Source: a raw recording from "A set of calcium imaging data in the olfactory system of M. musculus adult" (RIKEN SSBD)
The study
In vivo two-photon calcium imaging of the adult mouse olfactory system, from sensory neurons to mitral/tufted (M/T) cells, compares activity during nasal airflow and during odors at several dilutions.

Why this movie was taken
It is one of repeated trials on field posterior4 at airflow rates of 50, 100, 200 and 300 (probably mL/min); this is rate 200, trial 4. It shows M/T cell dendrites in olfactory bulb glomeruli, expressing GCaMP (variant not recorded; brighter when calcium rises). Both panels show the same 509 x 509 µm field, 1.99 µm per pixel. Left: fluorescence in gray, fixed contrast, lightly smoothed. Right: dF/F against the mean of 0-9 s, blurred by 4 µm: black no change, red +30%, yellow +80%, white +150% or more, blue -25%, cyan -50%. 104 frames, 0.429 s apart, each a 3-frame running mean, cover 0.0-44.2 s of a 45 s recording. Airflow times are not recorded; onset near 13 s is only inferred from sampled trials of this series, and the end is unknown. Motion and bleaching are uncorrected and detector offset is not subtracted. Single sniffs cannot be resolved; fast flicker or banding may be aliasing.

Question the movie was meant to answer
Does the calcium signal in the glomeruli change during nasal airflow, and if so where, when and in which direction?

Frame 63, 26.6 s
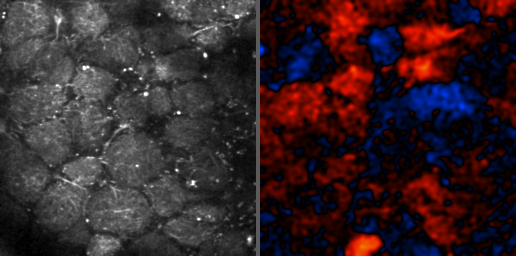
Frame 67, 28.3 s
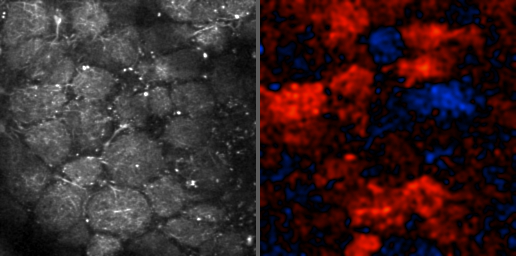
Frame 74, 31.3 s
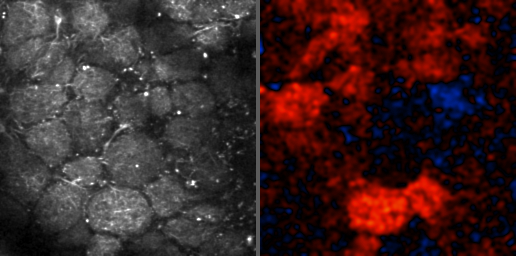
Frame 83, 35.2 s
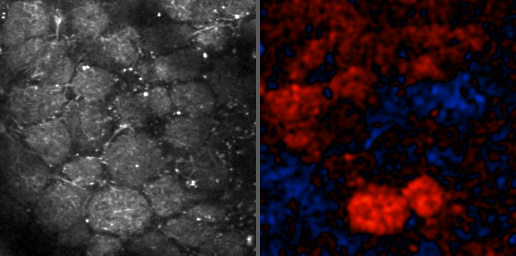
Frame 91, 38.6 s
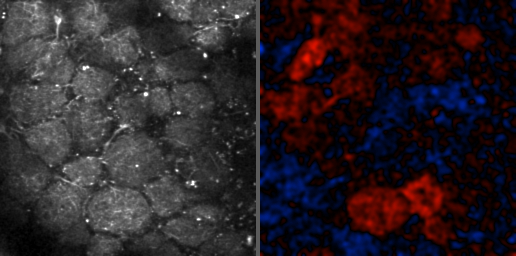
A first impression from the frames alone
Slow second excitation several seconds after airflow. After apparent offset the large round tuft builds over seconds to nearly +30%, then wanes and partly recovers. Its neighbor, suppressed during airflow, rises too. This is too late and slow for direct mechanical onset drive or calcium clearance. According to the notes it recurs in repeats at this rate but not at lower rates, which suggests a flow-dependent network or sensory aftereffect.

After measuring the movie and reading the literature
Strong airflow leaves a delayed glomerular afterglow
In one field of one mouse's olfactory bulb, a large glomerulus brightens again several seconds after strong nasal airflow apparently stops but not after weaker airflow, while its right-hand neighbor brightens after air of every strength tested.

What could not be tested comes first. There is no breathing, pressure or stimulus record, no sensory-axon movie, and only one trial each at rates 50, 100 and 300. The cause is therefore open, and everything below is one field in one mouse.

The observation itself holds. At rate 200 the large glomerulus at the lower margin gives a burst when the air starts, drops to a small rippling signal, is back at baseline at 24.9 s, then climbs over six seconds to +42% at 31.3 s, 18 times the baseline scatter, before fading and partly recovering. The central glomerulus stays flat, drift is below a third of a pixel and the tuft's texture is preserved, so focus, bleaching or frame averaging cannot account for it.

The second rise appears in 4 of 4 movies at 200 or 300 and in 0 of 2 at 50 or 100, where the glomerulus stays bright during flow and then decays. A glomerulus at the left does the same. At 300 the large glomerulus is still below baseline about six seconds after the inferred end of flow and reaches half-rise at 32.2 s, against 27.5-29.2 s at 200; that delay rests on one trial and is small or absent in the left glomerulus.

The right-hand neighbor is a different case. It rises at the inferred offset in 6 of 6 movies, including rate 50 where it was hardly suppressed beforehand. The first reader's statement that the effect is missing at lower rates is true of the large glomerulus and false of its neighbor.

A wider test limits the story. Over 49 automatic regions, those that burst and then collapse rise late in only 4-6 of 16-18 cases at 200 and 8 of 17 at 300, and the level during flow does not predict the level afterwards. One glomerulus collapses below baseline and never overshoots. So collapse followed by rebound describes two glomeruli, not the field, and they were picked after looking. Late maps at low and high rates also resemble each other in part (0.42-0.69).

My reading, at about even odds, is that in a few glomeruli strong flow imposes a suppression or adaptation that outlasts the air, with overshoot as it lifts. Altered breathing or anesthetic state is the main rival and is not excluded.

Off-responses and rebound firing after odors are known in the mouse bulb (a check is the nearest opened paper; also). What remains new is a rate-dependent second rise after plain air in two glomeruli. The likely source paper, Iwata and colleagues 2017, could not be opened and may plot these traces in Figure 1E. Repeats at 100 and 300 with breathing recorded would decide most of this.

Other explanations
Change in breathing or brain state after strong flow, about 30%: unrecorded. For: whole-field level is up 8-11% late in the main movie, and late maps at low and high rates also correlate (0.42-0.69), so part of the late pattern is common to all rates. Against: selective map, flat D, F below baseline, A still down at 300 while B rises, maps alike at 200 (0.80-0.89). Not excluded.
Residual odor, pressure or humidity change in the nose after strong flow, about 15%: untested.
Focus shift, drift or bleaching, under 3%: drift at most 0.45 px, texture kept (0.89-0.93 against 0.96-0.98), puncta +3 to +4%, repeated and tied to offset.
Slow calcium clearance, under 2% for A at 200 and 300: signal first returns to about baseline or below, then rises. Decay does explain A at 50 and 100, and the upper-right tuft.
B's glow spreading into A, under 3%: after offset A and B correlate at -0.76 and -0.78 at 100 and 50, and at 300 A is below baseline while B is up.
Processing: a 3-frame mean (about 1.3 s) and 4 um blur cannot create a six-second rise, and the effect is in the gray panel as well as the baseline-referenced panel. The 0-9 s baseline and unknown black level affect the size in percent, not the presence or timing. Aliasing of breathing cannot be excluded for ripples, but is unlikely to give the same slow rise in 4 of 4 high-rate movies.

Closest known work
Passages around search words were read, not whole papers.
NEAREST: PMC3578271 (opened): odor-OFF responses in mouse juxtaglomerular neurons, and rebound firing in 4 of 7 odor-inhibited neurons. Same kind as B; differs: odor, brief pulses, juxtaglomerular cells, prompt.
PMC4219419 (opened): mitral cells occasionally give off-responses to odor; no airflow.
PMC11908152 (opened): mouse M/T glomeruli whose response rises then falls with odor concentration, modeled by inhibition. Like A's weaker sustained response at high drive; no late second rise in passages read.
PMC3027679 (opened): nasal flow rate reshapes rat bulb activity; no aftereffect in passages read.
PMC3610170 (opened): odor offset can give apparent responses through sniff bursts in awake mice; supports the breathing rival.
PMC8691435 (opened): clean-air responses in honeybee glomeruli; no offset passage found.
PMC8059884 (opened): diverse glutamate input dynamics, including slow rises; odor.
PMC6666444 (Lecoq 2009, peripheral adaptation): could not be opened.
LEFT AS NEW: only that, in two glomeruli, a second rise after plain airflow appears at high but not low rate, and in one of them starts later at 300 than at 200.

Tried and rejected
The general rule 'collapse during strong flow, then a second rise' was tested over 49 regions and failed, so it is dropped. Drift, focus change and bleaching rejected. Spread from B into A rejected. Late pattern inside A against onset pattern: correlations from -0.25 to 0.46, inconsistent, no claim. A ripple of roughly 2.6 s in A during flow: detrended between-trial correlations from -0.11 to 0.98 and possible aliasing, not pursued. Rate-graded delay as a general feature: dropped; E's center shifts by only about 1.7 s (26.2 to 27.9 s) and its left-edge region does not shift (25.3-26.2 against 26.2 s). Lower-left glomerulus C varies between trials (+0.43 in 200_3, +0.08 in 200_4 at 40-44 s), not used.

